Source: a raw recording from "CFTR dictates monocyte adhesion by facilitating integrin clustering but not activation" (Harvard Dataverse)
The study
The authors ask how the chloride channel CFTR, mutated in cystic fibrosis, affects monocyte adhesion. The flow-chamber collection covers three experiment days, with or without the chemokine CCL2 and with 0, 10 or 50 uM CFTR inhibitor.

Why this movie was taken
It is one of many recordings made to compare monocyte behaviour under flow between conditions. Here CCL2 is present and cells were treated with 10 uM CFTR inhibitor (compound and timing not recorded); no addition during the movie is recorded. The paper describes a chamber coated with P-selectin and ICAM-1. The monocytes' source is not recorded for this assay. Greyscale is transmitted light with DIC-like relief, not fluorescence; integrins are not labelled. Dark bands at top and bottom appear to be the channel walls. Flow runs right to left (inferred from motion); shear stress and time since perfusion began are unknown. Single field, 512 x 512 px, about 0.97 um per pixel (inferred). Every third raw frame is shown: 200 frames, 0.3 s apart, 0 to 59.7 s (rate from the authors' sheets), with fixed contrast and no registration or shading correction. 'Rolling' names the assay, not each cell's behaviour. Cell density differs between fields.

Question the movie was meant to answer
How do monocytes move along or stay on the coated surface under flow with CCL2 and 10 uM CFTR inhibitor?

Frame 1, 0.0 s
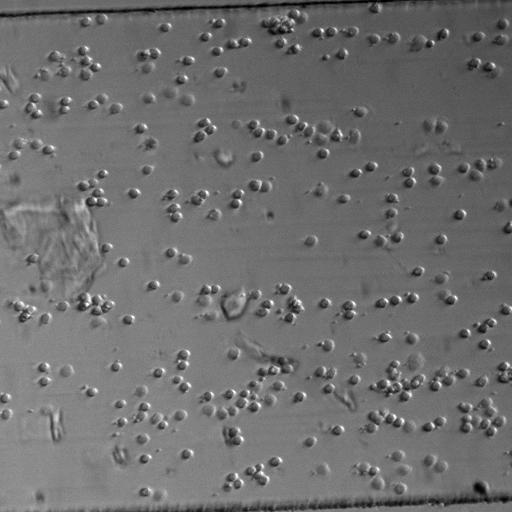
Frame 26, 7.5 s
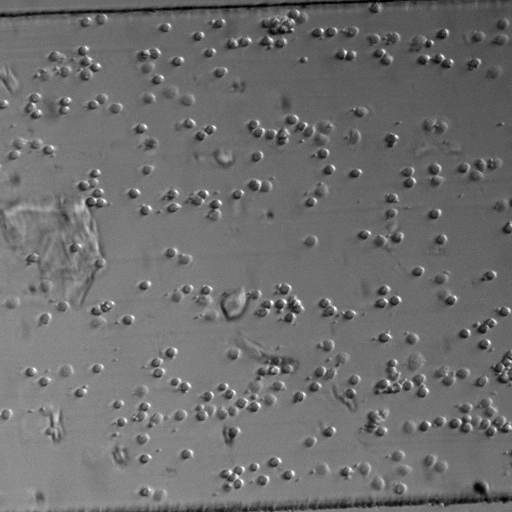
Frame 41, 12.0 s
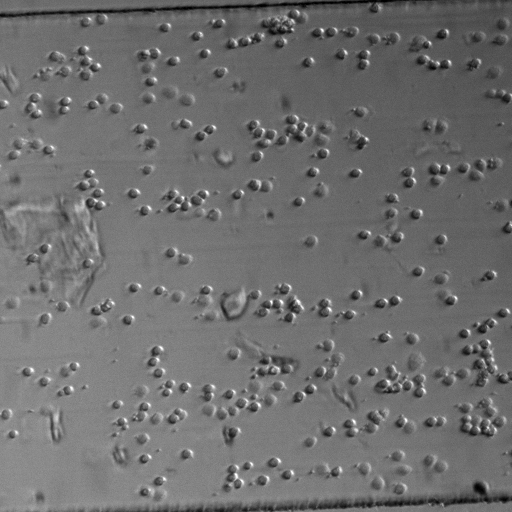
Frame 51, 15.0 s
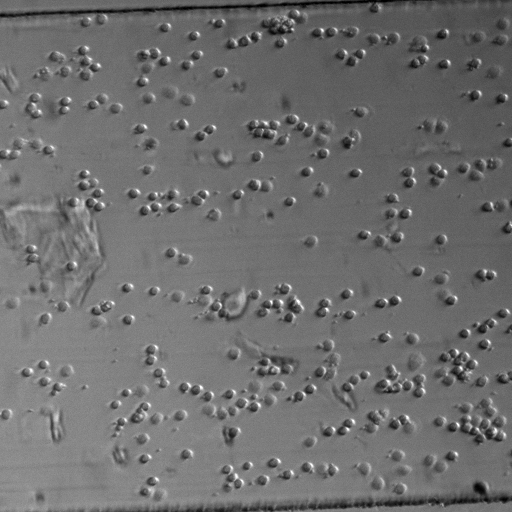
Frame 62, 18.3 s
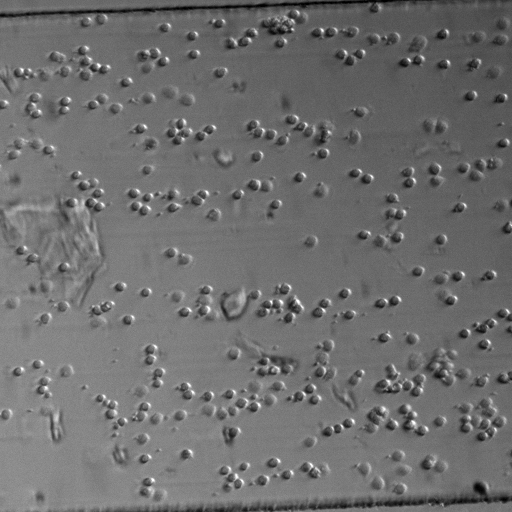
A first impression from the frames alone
Held compact monocytes seem to turn into the pale, flat type in place. Seen: a few cells that keep their positions from 0 s begin with strong round relief and end low-contrast and broader or oval. The cell by the strand is compact to about 31 s and clearly paler by about 37-40 s; the oval one fades gradually. A compact held pair close by keeps its sharp relief throughout, so a general focus change is unlikely. Inference: the pale class may be a later stage of adhesion, flattening by β2 integrin on ICAM-1, and not only dying or out-of-focus cells. That would give a visible clock for arrest to spreading without an integrin label. Swelling, possibly altered by the channel inhibitor, or early death could look similar. This is judged by eye on contact sheets.

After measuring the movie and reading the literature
Some stuck monocytes fade in place, perhaps flattening
In this one-minute movie 12 checked immune cells held on the coated surface slowly lose their rounded look without moving, and the 7 whose size could be followed also broaden, which fits flattening but does not prove it.

Four tests that would settle this cannot be run on these files: reflection interference for contact area, a viability dye, a focal series and a beta2-blocking antibody. What can be said is narrower than the first reader's proposal.

Monocytes held on the P-selectin/ICAM-1 surface mostly look like compact beads with one bright and one dark flank. In the main movie 12 hand-checked cells lose relief without moving, ending at 0.49-0.74 of their starting value. The automatic census found 17 of 109 compact-start positions below 0.75; I kept 11 by eye and added one it had missed. All three cells named by the reader fade, but the one by the strand does so from the first frame rather than at 31-40 s. The stage, brightness and overall sharpness are steady. Held cells such as (395,300) do not change, yet 5 of 8 comparison cells faded part way, so this is a continuum.

Frame selection or averaging did not create the fading: it is visible in unaveraged single frames, there is no projection, and the contrast is fixed. Measurements did use medians of 5-10 frames at about 1 um per pixel, which could soften a jittering cell; jitter was not measured.

Is it flattening? In all 7 cells measured the half-height footprint grew (7-42%) and the peak phase fell to 0.60-0.78, while the integral fell less, to 0.77-0.89. An untreated cell in field 6 went from 49 to 90 px with integral 0.98. Some cells end oval or lobed. Against this, a constant-mass flattening fit beat blur in only 2 of 8 cells, lost in 3 and tied in 3; one fading cell did not grow at all; and the integral can err by a quarter in single frames. Only one of the reader's three cells has a firm area gain. I put flattening at about 60%, swelling being the main rival.

The cause is untested. Faders occur in two untreated fields (2 cells measured, at least 3 by eye), so neither CCL2 nor inhibitor is required, but rates cannot be compared: two fields of the same nominal condition gave 12 cells and 1 marginal cell. No new arrival held for 30 s or more faded, 0 of 12 and 0 of 30, so no arrest-to-spreading clock is shown.

Monocyte spreading after attachment is known; the nearest paper I opened measured it on fibronectin by interference reflection (PMC4528201). The source paper could not be read. What remains is a practical caution: 'adherent' cells in such movies may mix compact and flattened states.

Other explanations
1. Swelling with little loss of content, about 18%: gives the same fall in peak and gradient; round ends fit it; oval and lobed ends do not. An effect that requires the inhibitor is disfavoured, since untreated fields have faders. 
2. One cell rising or going out of focus, about 10%: blur fits as well or better in 6 of 8 faders. Against: blur of sigma 1.5 raised half-height area only from 54 to 55 px, while 6 of 7 measured faders grew 17-42%; the seventh, +7%, is not decisive. Gaussian blur is only a stand-in for true defocus, and positional jitter was not measured. 
3. Death or slow leakage, about 10%: no abrupt step seen; but an 11-23% lower integral in the main movie allows some leakage, and (465,334) fits it or a positional shift. 
4. Global focus, light or drift, under 2% for the main movie: checks exclude it; untreated field 5 has one affected window. 
5. Cell replacement or passing neighbours: time strips exclude it for the 12 but it made many automatic hits.

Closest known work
Nearest opened: PMC4528201: human monocytes on fibronectin by interference reflection; uninfected cells quickly begin to spread, contact area rising linearly at about 15 um2/s. Same: an attached monocyte broadens. Differs: VLA-4/fibronectin, true contact area, and cells simply added to a chamber for the spreading films. 
PMC13685610 (opened in passages): names spreading as the step after firm adhesion. 
PMC11219036 (opened in passages): neutrophils lose 5-8% of volume on spreading, then swell 15% by 20 min. Differs in cell, stimulus and pace. 
PMC9692129 (search opening only): P-selectin activates neutrophil beta2 integrin within minutes. 
Left as new: only that unlabelled relief in this kind of movie registers such a change, in a small, field-dependent share of held cells.

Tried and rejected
Fixed-threshold area and first phase/rms measures: noisy or contaminated by neighbours. Blur-versus-enlargement fits: inconclusive, 2 for, 3 against, 3 tied under constant mass; the free-amplitude enlargement fit has one more parameter than blur, so its smaller residuals were not used as evidence. Automatic rates per condition: rejected, many false hits outside the main movie. Arrest-to-fade clock: no fading arrivals; the one hit, in the 50 uM CCL2 field, was a dark patch. CCL2 or dose effect: not claimed, one or two fields per condition. Partly fading comparison cells (5 of 8) are reported, not discarded. Searches 13, 14, 23, 24, 27, 28, 30, 31, 32 found no paper on this exact transition.

